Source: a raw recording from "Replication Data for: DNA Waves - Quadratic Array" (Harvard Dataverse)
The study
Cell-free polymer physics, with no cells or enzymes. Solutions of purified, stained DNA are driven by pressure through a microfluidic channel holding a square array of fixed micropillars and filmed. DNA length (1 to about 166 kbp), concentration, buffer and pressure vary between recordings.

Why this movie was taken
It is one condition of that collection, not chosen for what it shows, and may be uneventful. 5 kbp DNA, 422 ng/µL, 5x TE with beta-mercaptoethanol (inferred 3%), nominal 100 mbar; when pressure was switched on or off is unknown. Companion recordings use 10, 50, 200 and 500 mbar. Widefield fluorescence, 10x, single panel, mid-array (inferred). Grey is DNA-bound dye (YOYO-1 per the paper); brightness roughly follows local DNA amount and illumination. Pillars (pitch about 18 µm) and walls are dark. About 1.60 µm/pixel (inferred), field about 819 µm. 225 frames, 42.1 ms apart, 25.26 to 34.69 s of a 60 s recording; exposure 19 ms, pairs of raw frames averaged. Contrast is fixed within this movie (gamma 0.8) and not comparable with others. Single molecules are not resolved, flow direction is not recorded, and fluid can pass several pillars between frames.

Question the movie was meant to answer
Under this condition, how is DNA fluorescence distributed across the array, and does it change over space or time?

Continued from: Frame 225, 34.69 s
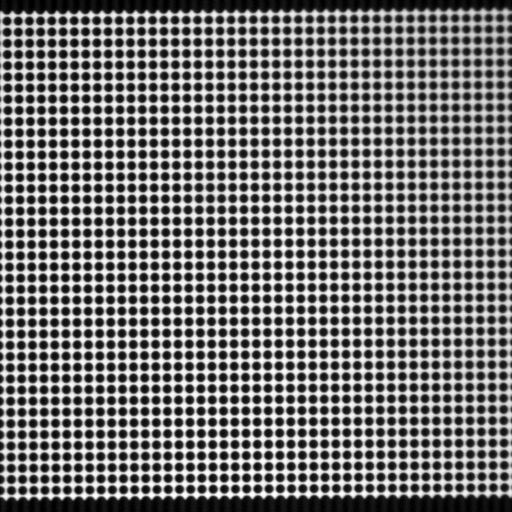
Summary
This cell-free fluid is purified 5 kbp DNA, carrying an intercalated dye, in the spaces of a fixed pillar array. Each chain is about 1.7 µm long when stretched, and at 422 ng/µL the coils probably overlap but entangle weakly at most. The pillars repeatedly shear and stretch them as they pass. In other work, long, concentrated DNA stores enough elastic stress in such arrays to form vortices and moving concentration bands.

Here the DNA filled the array from wall to wall and stayed evenly distributed from 25.26 to 34.69 s while it flowed. A faint fluorescence texture drifted from the softer, dimmer end toward the sharper one throughout, typically at 0.6 to 0.7 mm/s. The DNA in view was therefore replaced about seven times. No band, wake or depleted zone formed or passed; moving bands of about half a percent or more should have been detected. Overall brightness fell by only about 0.3 percent.

Two faint bright specks crossed part or all of the field. One, from about 30.0 s, crept along a pillar row at about 0.25 mm/s and stopped three times, for 0.6 to 1.2 s, between pillars in line with the flow. The other crossed in an open lane at 1.25 mm/s between 33.26 and 33.89 s.

Short chains probably recoil within milliseconds to tens of milliseconds, about the 14 to 28 ms needed to pass one pitch or less, and have little slack. They therefore probably stored too little stress to sort themselves into bands.

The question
The DNA fluorescence is distributed evenly across the array, and it shows no resolved change over space or time apart from a fixed, probably optical gradient, a fixed dull patch and the two passing specks. The frames at 25.26, 27.53, 29.85, 33.26 and 34.69 s show the same filled gaps, and the intermediate frames agree.

The movie answers the distribution question clearly for this field and these 9.4 s, at 10x. It also shows that the solution was flowing, at a roughly constant speed. It answers only partly for the condition as a whole, because the rest of the 60 s recording and other parts of the array were not seen. It does not show whether chains were stretched, or whether small vortices carried equally concentrated DNA.

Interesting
1. The flowing DNA shows no sorting into moving bands. In related arrays of triangular pillars, 48.5 kbp DNA formed waves only above a ratio of relaxation to transit time of about 100 [PMC10603618]; here that ratio is probably about 1 or less. Confidence is high in the evenness and the flow, moderate in the cause. The companion recordings at 10 to 500 mbar show no moving bands either. Varying DNA length at fixed mass concentration would test it; polarised light would reveal alignment.

2. A bright speck stops and restarts between pillars in line with the flow, while another passes without pausing in an open lane. The first could be a DNA-rich clump or stained contaminant held in stagnant fluid or sticking briefly to a pillar. Confidence is high in the motion and low in the identity. Higher magnification, and filtered or enzyme-digested DNA, would separate these.

3. At 200 and 500 mbar the companion recordings show faint fixed streaks along the flow, and a trace of the same pattern, about 0.3 percent, may be present here relative to 50 mbar. DNA focused into lanes upstream, or pillars bending slightly under pressure, could cause it. Confidence is low. An unbound-dye control at the same pressures would tell them apart.

